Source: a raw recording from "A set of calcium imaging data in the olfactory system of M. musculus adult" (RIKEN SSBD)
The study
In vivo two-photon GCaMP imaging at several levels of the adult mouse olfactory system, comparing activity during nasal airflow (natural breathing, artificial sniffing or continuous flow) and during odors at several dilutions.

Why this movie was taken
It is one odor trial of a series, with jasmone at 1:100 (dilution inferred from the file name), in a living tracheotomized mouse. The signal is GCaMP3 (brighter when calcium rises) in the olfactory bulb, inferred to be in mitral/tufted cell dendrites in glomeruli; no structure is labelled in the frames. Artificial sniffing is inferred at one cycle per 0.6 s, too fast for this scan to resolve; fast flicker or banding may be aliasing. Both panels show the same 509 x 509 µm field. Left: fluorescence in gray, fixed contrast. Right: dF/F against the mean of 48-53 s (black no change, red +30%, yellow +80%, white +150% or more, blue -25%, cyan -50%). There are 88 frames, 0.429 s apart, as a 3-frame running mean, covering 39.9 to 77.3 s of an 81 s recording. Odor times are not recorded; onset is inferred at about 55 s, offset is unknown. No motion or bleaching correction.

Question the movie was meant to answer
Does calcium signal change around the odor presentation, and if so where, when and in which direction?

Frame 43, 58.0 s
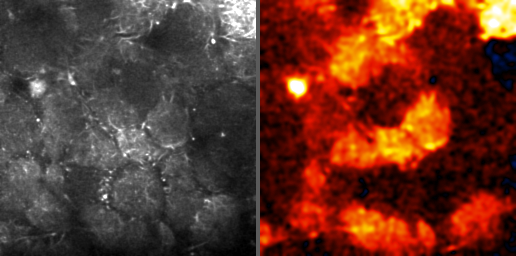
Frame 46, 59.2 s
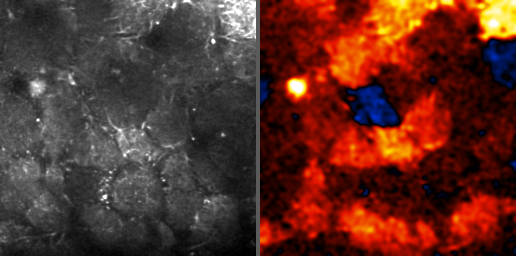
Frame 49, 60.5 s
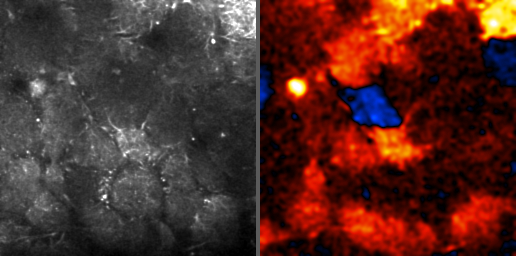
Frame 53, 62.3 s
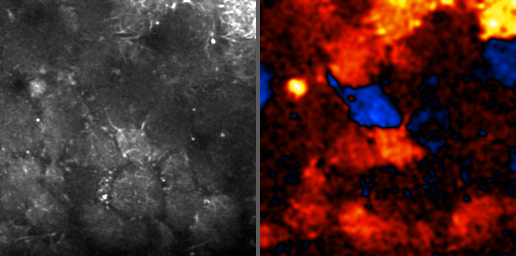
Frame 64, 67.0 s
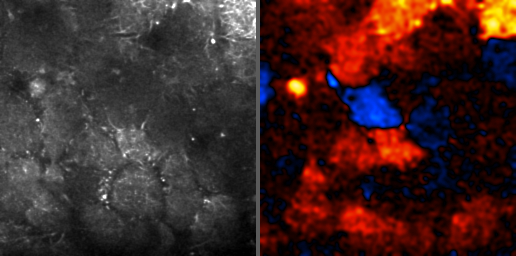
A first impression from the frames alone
One glomerulus runs through excitation, cut-off and a sustained late rebound. Seen: calcium rises to about 70-80%, falls to baseline by about 61.4 s, dips marginally, then rises from about 70 s to about 25% and holds to the end with sharp borders. The excited middle glomerulus next to it kept about 20-50% through the cut-off, so loss of odor cannot explain it. Earlier notes report the same sequence in two repeat trials. Known: GCaMP3 decay is too fast to hold this plateau without ongoing drive. Inference: the response is probably non-monotonic in concentration, because falling jasmone crosses the range that excites without blocking. A true offset response or release from inhibition is also possible. The rebound may be a second passage through the preferred concentration, not a coded odor-off signal.

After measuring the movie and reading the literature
A glomerulus goes silent during odor, rebounds after
In all three jasmone trials in one field, one input module of the mouse smell center responded briefly, fell silent while most of its responding neighbors stayed active, and came back on about two seconds after those neighbors' responses ended, staying on to the end of the excerpt; a very similar pattern was published in 2024 for another odor and traced to sensory neurons that appear to be driven too hard to fire.

The olfactory bulb is divided into glomeruli, each fed by sensory neurons carrying one receptor type. The first reader reported that one small round glomerulus responded to jasmone, shut off while odor was still present, and came back on after it.

The sequence is real, in 3 of 3 trials of one field. It is also rare: of 11-12 strongly responding hand-placed regions, only this one shows the full course. In the main movie calcium peaks at +119% at 56.7 s, is below 10% by 60.6 s, and climbs again with half-rise at 70.0 s to about +46%; the repeats reach half-rise at 70.8 and 70.5 s. About 6 s of plateau is visible before the excerpt ends. Percentages depend on an unknown display offset, but the order does not. Motion, saturation, repeated frames and spill do not explain it, and a 3-frame mean cannot create a rebound. A sustained dip below baseline appears in one trial only.

Odor drive had not ended during the silence: the glomerulus next door held at about +40 to +60% and others responded until about 68 s. Those cleared by about 70 s, so slow indicator decay cannot hold this plateau.

Why it happens is untested here: there is no other dilution, no sensory-axon movie, no odor trace. The best account comes from PMC11633753. For strong ethyl tiglate, the most sensitive glomerulus responds briefly, drops to or below baseline, and rebounds after odor; the cut-off was already present in sensory axons and survived presynaptic blockers, and a model with sensory neurons held too depolarized to spike reproduces it. I give this about 55% here.

One indirect test came out weak. If the cut-off marks the most sensitive glomeruli, early onset should predict collapse; the rank correlation was 0.70, 0.32 and 0.45, significant in one trial of three, and some glomeruli that kept responding started earlier than this one in every trial. Blurred timing and high dose could hide the relation: the published primary glomerulus also lags at strong doses. But the result leaves inhibition within the bulb, with later release, as a serious rival (about 30%; PMC11908152).

Two neighbors also end away from baseline. The triangular one is only partly suppressed and stays up, with no re-rise in trial 2; the middle one falls below baseline and does not return in view. Whether these are graded versions of one process is a guess.

The source paper could not be read, so whether Fig. S4 shows this is unknown. What remains new is modest: jasmone, and the differing neighbors.

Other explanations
1) Inhibition within the bulb and its release after odor (about 30%). For: non-monotonic mitral/tufted glomeruli are common and modeled by inhibition (PMC11908152); the middle glomerulus stays below baseline; onset order here does not cleanly mark the cut-off glomeruli as most sensitive. Against: the plateau lasts about 6 s with other glomeruli at or below baseline; for ethyl tiglate the cut-off was already in sensory axons. Untested here.
2) A true odor-off response (about 7%). For: follows odor off in 3/3 trials; offset cells exist among juxtaglomerular neurons (PMC3578271), described as transient. Against: it also responds at onset, and the rebound is slow and sustained.
3) Residual jasmone alone (about 5%; compatible with the main explanation). For: slow rise, long plateau. Against alone: needs a block step to explain silence at high dose. Untested.
4) Artefact (about 2%). Against: shift at most 0.2 px, glomerulus-shaped border, opposite sign in the adjacent glomerulus, 3/3 trials. The 3-frame running mean blurs times by about 0.4 s either way but cannot create a rebound.
5) Blood flow or airflow change (about 1%). Against: neighboring glomeruli change in opposite directions.

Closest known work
Nearest, opened: PMC11633753 (Sci Adv 2024). Same: mouse, mitral/tufted dendrites in glomeruli; at high concentration the most sensitive glomerulus responds briefly, drops to or below baseline during odor and rebounds after it, with a delay that grows with stimulus strength; the cut-off also occurs in sensory axons; explained by depolarization block. Differs: ethyl tiglate, GCaMP6f, one primary glomerulus per mouse. Left as new here: another odor (jasmone), and two neighboring glomeruli that also end away from baseline.
PMC11908152 (opened): non-monotonic concentration responses in mitral/tufted glomeruli linked to high affinity; attributed to inhibition, said not to be rapid adaptation; no post-odor rebound in the passages read.
PMC3578271 (opened): transient offset responses in juxtaglomerular neurons; other cell class, no on-off-on sequence.
PMC7335155 (opened): mixture antagonism in sensory neurons; nothing on rebound in the passages returned.
PMC9757753 (fly depolarization block, cited in PMC11633753): not in the open collection, not read.
PMC6397952 (not opened; abstract opening only): mitral/tufted cells selective for concentration increases or decreases.

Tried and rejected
Went against my reading: onset order as a marker of sensitivity (significant over glomeruli in 1 of 3 trials; over 8-px tiles rho 0.45, 0.11, 0.38, but neighboring tiles are not independent; sustained glomeruli with earlier onset than this one in 3/3 trials). A reproducible dip below baseline (1 of 3 trials). A triangle rebound in every trial (absent in trial 2). My first draft's 'at least 7 s' plateau (about 6 s above 75% of its late level).
Rejected artefacts: drift or refocus, repeated frames and saturation, chance (random discs; discs within 40 px of this glomerulus or 35 px of the triangle were excluded), spill from surrounding tissue, display offset (order unchanged).
Excerpting and averaging: the file covers 39.9-77.3 s of 81 s, so the end of the rebound is cut; the 3-frame mean blurs onset latencies, which weakens the onset test.

